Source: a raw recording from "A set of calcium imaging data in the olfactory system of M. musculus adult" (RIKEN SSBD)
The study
In vivo two-photon GCaMP imaging of the adult mouse olfactory system (sensory neuron cell bodies, their axon terminals in glomeruli, and mitral/tufted cells), comparing activity during nasal airflow and during odors at several dilutions.

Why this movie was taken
It is one of many odor recordings, most of them narrow strips scanned at about 28 Hz to follow single sniff cycles. A tracheotomized mouse on artificial sniffing (one cycle per 0.6 s, inferred) received valeraldehyde 1:100 (inferred from the label 'Var100') for 12 s. GCaMP3 reports calcium in mitral/tufted cells, inferred to be dendrites in glomeruli. Both panels show the same 346 x 24 µm strip, 0.66 µm per pixel. Top: gray fluorescence, lightly smoothed. Bottom: dF/F against the 48-53 s mean, blurred by 4 µm: black no change, red +30%, yellow +80%, white +150% or more, blue -25%, cyan -50%. The 293 frames, each the mean of 3 scans and 0.096 s apart, cover 48.0-75.9 s of an 81 s recording. Odor timing was not recorded; onset near 55 s (so offset near 67 s) is inferred from other trials in the series. There is no breathing trace and no motion or bleaching correction; detector offset is not subtracted.

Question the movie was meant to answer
Does mitral/tufted calcium signal change around the odor exposure, and if so where, when and in which direction?

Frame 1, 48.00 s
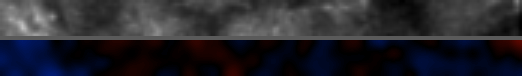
Mitral and tufted cells, the output neurons of the olfactory bulb, are resting between odors here, with only small calcium fluctuations. Each typically sends one apical dendrite into a single glomerulus, where axons of sensory neurons sharing one odorant receptor excite it with glutamate. Periglomerular and other local interneurons shape that drive and can inhibit the dendrites, so an odor may raise calcium in some glomeruli and lower it in others. Depolarization and spikes that spread into the tuft open voltage-gated calcium channels, and GCaMP3 reports the calcium, smoothing fast events. Because sensory neurons also respond to airflow in other work, artificial sniffing may keep these cells rhythmically active even without odor. The experiment will ask how valeraldehyde, a five-carbon aldehyde, changes that activity.

At 48 s, before the inferred onset, resting fluorescence forms several patches separated by darker gaps, probably dendritic tufts of neighboring glomeruli, though the narrow strip cuts off their outlines. The brightest patch, at one end, contains fine strands that look like dendritic branches; its brightness may reflect indicator level as much as calcium. It sits slightly below its baseline mean while parts of the middle sit slightly above, which could be sniff phase, spontaneous activity, noise or slight tissue movement; one frame cannot distinguish these.

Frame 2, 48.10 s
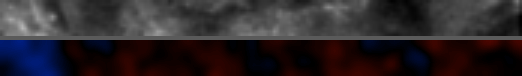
The tufts remain at rest, and nothing here stands out clearly from frame-to-frame flicker. The brightest tuft, at one end, stays below its baseline mean and dips slightly further, while most of the remaining strip drifts from mixed values to slightly above baseline. The low area ends close to the edge of that tuft, as expected if dendrites in one glomerulus share their input and fluctuate together, but two frames cannot establish this.

The interval spans only about a sixth of an artificial sniff. Airflow-driven input could therefore be lifting calcium in some glomeruli while another is at a different phase. A small movement in depth could also dim the bright strands, although they keep nearly the same sideways position. Only a repeat every 0.6 s or so would favor sniff coupling. These shifts set the background that any valeraldehyde response must exceed.

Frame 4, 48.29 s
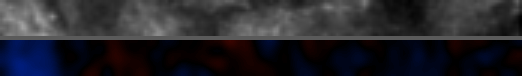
The mitral and tufted cells are still at rest, with no calcium event that stands out from the flicker. The tuft at one end has stayed below its baseline mean in every frame so far, about 0.3 s or half an artificial sniff, which makes independent frame-to-frame noise an unlikely explanation. Its dendrites may be in a low phase of airflow-driven input or a slower spontaneous lull, or they may have shifted slightly in depth. If the sniff is responsible, this tuft should recover over roughly the next half cycle; a longer low would point to slow activity or drift.

Elsewhere, the weak rise holds at 48.19 s, then fades to mixed or slightly negative values by 48.29 s, across both tufts and the dim gaps between them. The change is only a few percent. GCaMP3 can follow a small part of each sniff even though it smooths it, so a sniff-linked ripple is as plausible as noise, and the strands show no sideways shift that would account for it.

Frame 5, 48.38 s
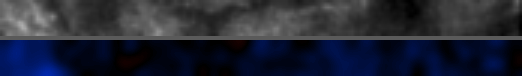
The mitral and tufted cells are still in their resting state, but fluorescence has now slipped slightly below the baseline mean along nearly the whole strip, leaving only small spots above it. Tufts and the dim gaps between them fall together by a similar small fraction. Separate glomeruli receive different receptor inputs, so a drop this uniform suggests a shared cause: either airflow-driven input ebbing in many glomeruli at once, or a slight brain movement or change in overall signal level. The dim gaps probably hold out-of-focus dendrites, so they do not settle the matter.

The weak rise at 48.10-48.19 s followed by this dip would fit part of a 0.6 s sniff cycle, which predicts another rise near 48.7-48.8 s. The end tuft remains the lowest region and shows no clear recovery, with its deepest point now near its inner edge. Strands there keep their positions, which argues against a large sideways shift but not a change in depth.

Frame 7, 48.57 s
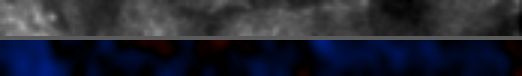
The mitral and tufted cells remain at rest, and the shallow dip across the strip has stopped deepening. It is broadest at 48.48 s; by 48.57 s the middle tufts and neighboring gaps have partly returned toward baseline, while the half farther from the bright end tuft stays slightly low. This easing is no larger than the usual flicker, so it could be the start of the rise that sniff coupling predicts near 48.7-48.8 s, or just noise.

The end tuft is more informative. It has now stayed low for about 0.57 s, nearly a whole artificial sniff, without the recovery expected if it were simply in a low sniff phase. That weakens the sniff explanation and favors a slower lull in its dendrites' input or firing, or a small depth offset. Bleaching is unlikely, since it would make these early frames brighter than the 48-53 s mean, not dimmer.

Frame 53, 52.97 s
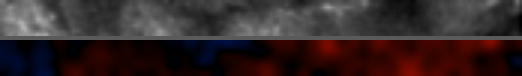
The mitral and tufted cells are still in their pre-odor state about 2 s before the inferred valeraldehyde onset, but they are not silent: a weak ripple now clearly repeats every 0.6 s, the artificial sniff period. Most tufts and dim gaps swing about 3-5% either side of their mean, and crests return cycle after cycle from 48.1 to 52.97 s. The strands show no sideways movement at this rhythm, so airflow-driven input is the likeliest cause, though rhythmic movement in depth is not excluded. The end tuft crests roughly 0.1 s before the other regions, so its decline at 52.97 s while the far half is 7-8% above baseline is a phase difference, which a single change in overall signal level could not produce.

The end tuft also carries a slower change. It stays about 4-10% low until 49.6 s, climbs above baseline within 0.2 s, and is often 5-14% high through 52.40 s. Such a reversible swing fits spontaneous change in its dendrites' input or firing; because the baseline averages 48-53 s, its early low is partly defined by these later highs.

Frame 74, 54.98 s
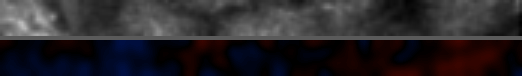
The mitral and tufted cells are still near resting activity just before the inferred onset, with no sustained valeraldehyde response. The far-half rise at 52.97 s did not last: nearly the whole strip is slightly below baseline at 54.40 s, so that rise was one crest of the airflow ripple rather than early odor drive.

Three more cycles have now passed at the same 0.6 s spacing and with the same small swing of about 3-4% either side of the mean. The last shows the order well: the end tuft rises first, by 54.50-54.59 s, and is falling by 54.78 s, while most other tufts and the dim gaps crest around 54.69-54.78 s. By 54.98 s the region near the end tuft is low and the far end is still slightly raised. So regular a ripple, with a consistent lead in one tuft, is well above flicker and supports airflow-driven input that reaches glomeruli at different phases. No sideways tissue movement accompanies it; depth movement cannot be excluded, and the gaps probably share it through out-of-focus dendrites.

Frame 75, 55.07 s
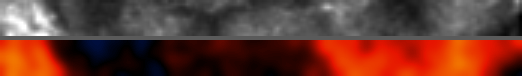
Mitral and tufted cells in some glomeruli have abruptly been excited, very probably by the first valeraldehyde-laden sniff, since the rise matches the inferred onset. Within one 0.096 s step, GCaMP3 fluorescence in the end tuft goes from near baseline to roughly 50% above it, and the far third or so of the strip rises by about 30-60%. This far exceeds the earlier flicker. So steep a rise suggests that many dendrites received a synchronized volley from sensory axons and fired together, opening calcium channels throughout their tufts.

The response is selective: the middle tufts rise only slightly, and the zone beside the end tuft stays near or just below baseline. That zone was already low, so it is not evidence of inhibition. The end tuft's strands brighten in place and its response stops sharply at its border, arguing against movement. The active far stretch, over 100 µm long, may contain more than one glomerulus; its dim gap probably includes out-of-focus dendrites.

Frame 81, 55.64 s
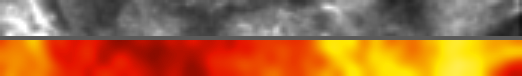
Mitral and tufted cells across nearly the whole strip have now been excited, and their calcium has risen and begun to fall within about one artificial sniff. The sparing of the middle at 55.07 s was therefore mostly a delay: its tufts start rising about 0.1 s later, peak at roughly 35-55% near 55.36-55.45 s, then fall back. The end tuft peaks first, near 55.26 s at about 80%, while the far stretch reaches about 85-105% near 55.36 s, with its brightest spots near 125%, and stays highest.

Sensory axons that respond strongly to valeraldehyde probably drive their glomeruli sooner, while weaker inputs or local inhibition could delay and limit the middle. Out-of-focus dendrites may add to the broad rise there. The end tuft's quick decline suggests that its drive ended early or was cut short by inhibition. It edges up again at 55.64 s, when the next sniff is due, but one small step cannot establish a second volley.

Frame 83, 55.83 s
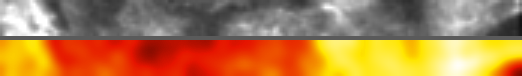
A second volley of excitation is probably reaching the mitral and tufted cells, about one artificial sniff after the first. The end tuft's small upturn at 55.64 s has become a real rise, from roughly 55% to just over 70% above baseline at 55.74 s, where it levels off. The far stretch climbs at the same time, from about 70-85% to 90-125%, and its brightest tuft approaches 150% locally, above its first peak. The middle is still flat or falling at 55.74 s and recovers only slightly by 55.83 s.

The roughly 0.5-0.6 s spacing and the repeated order, with the middle last, support sniff-timed input and a consistent delay in the middle, though its rise is still small. Far-stretch calcium had not returned to baseline, so the new influx, and slow GCaMP3 decay, would add to what remained. The end tuft stays below its first peak, perhaps through inhibition or weaker sensory input. The sharp border between far stretch and middle persists, suggesting separate glomerular inputs.

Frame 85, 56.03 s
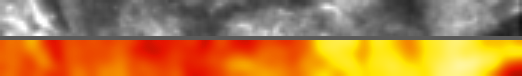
The second sniff-linked volley is now ending in the end tuft while calcium in the middle tufts is still climbing, so the glomeruli repeat their first-sniff order. The end tuft falls from about 70% above baseline to about 50% in 0.2 s. The middle rises from roughly 30-40% to about 40-50%, most clearly in the zone beside the end tuft and in patches of the middle tufts. This comes about 0.6 s after the middle's first peak, which strengthens the case for a consistent delay rather than a one-time late start.

The middle regains about its first peak level, but from a raised trough, so the second step is much the smaller: about 10-20% against 35-55%. Feedback inhibition from local interneurons, including inhibition of sensory axon terminals, could be weakening the drive, as could sensory adaptation or a GCaMP3 that is no longer at rest; the frames cannot separate these. The far stretch eases to about 80-105%, still the highest, so its mitral and tufted cells probably receive stronger or longer input. The opposite changes in the end tuft and middle argue against one shared brightness change.

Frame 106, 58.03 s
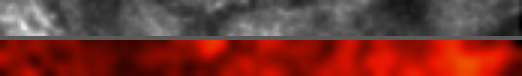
Valeraldehyde is still exciting the mitral and tufted cells on each sniff, but their calcium no longer climbs as high. Volleys recur near 56.3-56.5, 57.0 and 57.6 s. Peaks fall from about 60% to 43% in the end tuft, from about 80-110% to 50-75% in the far stretch, and from about 35-45% to 25-35% in the middle. Most of this loss is in the level between sniffs: far-stretch troughs drop from about 60-80% to 20-35%, while each sniff still adds about 20-35%, and 25-35% in the end tuft. So a standing component is fading faster than the sniff-timed volley itself.

The order survives: the end tuft and far stretch peak near 57.55-57.65 s and the middle near 57.84 s, about 0.2-0.3 s later. By 58.03 s the end tuft and far stretch are near a trough.

Sensory adaptation, transmitter depletion or inhibition of sensory terminals could remove the tonic drive, as could falling odor delivery; slow clearance of the first large calcium load and GCaMP3 nonlinearity may contribute. Bleaching is unlikely to cause so fast and uneven a loss.

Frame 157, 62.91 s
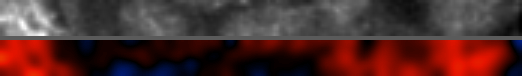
Mitral and tufted cells are still excited on each sniff about 8 s after the inferred onset, but their calcium now returns almost to baseline between volleys. The end tuft and far stretch fall from roughly 25-35% above baseline at 62.33-62.43 s to about 3-7% by 62.81 s. The end tuft then jumps to about 25% in one 0.096 s step as the far stretch rises again, about 0.6 s after the previous rise. The middle still lags by about 0.2 s, cresting at only 10-15% near 62.52 s before slipping to about baseline.

Since 58.03 s the far stretch has lost nearly all of its raised trough, which fell from about 20-35% to 3-7%, yet each sniff still adds about 20-30% there and about 30% in the end tuft. The end tuft's peaks have declined gently, from about 40% to 30%. The volley is therefore well maintained while the standing component disappears. Tonic sensory drive or firing between sniffs may have adapted, or inhibition may now silence the cells between volleys; clearance of calcium left from the large early responses could add to it.

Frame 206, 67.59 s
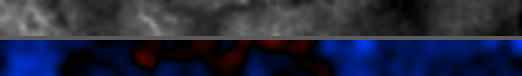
Valeraldehyde's excitation of the mitral and tufted cells has collapsed near the inferred offset, and the strongest responders have fallen below their pre-odor level. Until then each sniff still drove a clear volley: peaks stay at about 24-30% in the end tuft and 16-32% in the far stretch, the last near 66.54-66.63 s, with the middle's delayed crest of about 13-16% at 66.82 s. One sniff later the far stretch rises only about 5-11% at 67.11 s, while the end tuft stays below baseline. That small rise could be the last of the odor or airflow-driven input. By 67.59 s the end tuft is about 14% low and the far stretch 7-9% low, while the middle hovers near baseline.

The low is confined to the strong responders but deepest in the end tuft, not in the far stretch that rose most. Lingering inhibition, post-spike hyperpolarization or fatigued sensory input could each remove resting activity. The strands sit about 1 µm from their pre-odor position, but they already did several seconds earlier, when troughs only reached baseline, so that sideways shift alone does not explain the sudden drop; a change in depth could still contribute.

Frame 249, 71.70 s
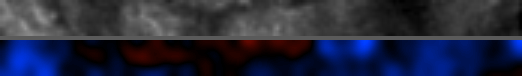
Mitral and tufted cells in the strongest valeraldehyde responders remain below their pre-odor level about 5 s after the inferred offset, while the middle stays near its own. The end tuft sits about 16-20% low throughout a whole artificial sniff and the far stretch about 3-13% low, some seven cycles after 67.59 s. Sniff phase therefore cannot explain the low, and no odor-sized volley returns.

The airflow ripple separates the two responders. The far stretch eases toward baseline around 71.41-71.50 s as one crest of a 0.6 s rhythm that continues through these cycles at about its pre-odor size. In the end tuft the ripple is almost gone, from about 3% either side of the mean before odor to below 1%, and in the middle it is roughly halved. A dimmer but unchanged tuft would lose only a fifth of its ripple, so the end tuft's cells probably receive or pass on less airflow-driven excitation, through adapted sensory neurons, lingering inhibition or reduced excitability.

The normal middle argues against uniform bleaching. Small lows and highs stay fixed in place, including along a middle strand, so slight displacement adds to the pattern.

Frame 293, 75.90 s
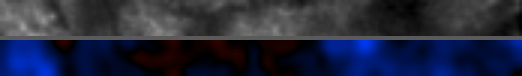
Mitral and tufted cells in the strongest valeraldehyde responders have still not regained their pre-odor level about 9 s after the inferred offset, but the end tuft is slowly recovering, from about 16% to 13% low. The far stretch averages about 7-8% low and comes within about 5% of baseline on each crest.

The airflow ripple still crosses the strip every 0.6 s. In the last cycle the end tuft is least low near 75.61-75.71 s, the far stretch and the middle crest at 75.71-75.80 s, and all then fall back. The far stretch keeps its pre-odor ripple, so its sensory neurons have not lost airflow drive. The end tuft's ripple is returning together with its brightness but remains about half its pre-odor size, which keeps adaptation, lasting inhibition or reduced excitability plausible for that glomerulus.

Lasting bleaching is unlikely, because in repeat trials the same strip starts with the end tuft about equally bright yet shows a similar low after odor. The fixed low spot at the edge of the far stretch is better explained by a small displacement. The secure result is sniff-timed excitation, strongest in the end tuft and far stretch, later and weaker in the middle; true suppression afterward is supported mainly in the end tuft.

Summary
Mitral and tufted cells receive odor input from sensory axons in glomeruli, and local interneurons shape it. From 48 to 55 s their calcium rippled by about 3-5% either side of its mean at the 0.6 s sniff period, with the end tuft leading by about 0.1 s, as airflow-driven input would produce. At 55.07 s, near the inferred valeraldehyde onset, the end tuft and far stretch rose steeply; the middle followed about 0.1 s later. First peaks were about 80% in the end tuft, 85-105% in the far stretch and 35-55% in the middle. A second volley came one artificial sniff later, and part of the far stretch approached 150%.

About 20 volleys followed one another every 0.6 s until 66.6 s. Peaks fell, mostly because the standing level between sniffs faded from about 65-80% in the far stretch to near baseline; after the first few sniffs, each still added about 20-30% in the strong responders. Excitation then collapsed, and by 67.5 s both strong responders were below their pre-odor level. The end tuft stayed about 12-18% low and the far stretch about 7-10% low to 75.9 s, recovering slightly, while the middle stayed near baseline. The far stretch kept its airflow ripple; the end tuft lost most of it, then partly regained it.

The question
Yes: calcium rises along nearly the whole strip from 55.07 s, first and most in the end tuft and far stretch, later and less in the middle (55.07-56.03 s). The increase is sniff-timed and lasts until about 67 s (62.91 and 67.59 s, kymograph). Afterward the end tuft and far stretch fall below baseline (67.59-75.90 s). Three repeat trials of the same strip show the same pattern, and in the one where the sniff ripple ran about 0.2 s later the response also started about 0.2 s later, so onset follows a sniff. The movie answers clearly for the increase, its place and its timing. The decrease is less certain: similar starting brightness in every trial makes lasting bleaching unlikely, and the end tuft's lost ripple supports reduced activity, but the tissue shifts by about 1 µm during odor in all four trials, so a change in depth could contribute. Odor timing is inferred, and without a blank or breathing trace valeraldehyde cannot be fully separated from a change in airflow.

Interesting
1. Odor rearranges the timing between glomeruli. Before odor the far stretch and middle both follow the end tuft by about 0.1-0.15 s; during odor the far stretch catches up to within about 0.03 s, while the middle falls back to about 0.2 s. Stronger drive may overcome inhibition and advance firing in the sniff, as reported for mitral cells [PMC7378796], while weaker input or inhibition delays the middle. I am sure of the timing, not its cause. Test: image sensory terminals and mitral/tufted dendrites together across dilutions, with local inhibition blocked.

2. The standing calcium between volleys fades over several seconds while the added volley changes much less, until each sniff stands almost alone. Tonic sensory drive may adapt, as glutamate release onto these dendrites can in other work [PMC8059884], or inhibition may silence the cells between sniffs; slow clearance of the early calcium load may also contribute. The pattern is clear; the mechanism is a guess. Test: record spikes or glutamate, or use a faster indicator, with and without interneuron silencing.

3. After odor the end tuft loses both brightness and most of its airflow ripple, while the far stretch is modestly dim with its ripple intact. Adapted sensory neurons could explain this: reduced peripheral input underlies glomerular habituation after longer odor exposure [PMC4585128]. Lingering inhibition is also possible. I am fairly sure of the difference, unsure of the cause. Test: repeat with blank trials, a calcium-insensitive reference label, longer recovery and paused airflow.

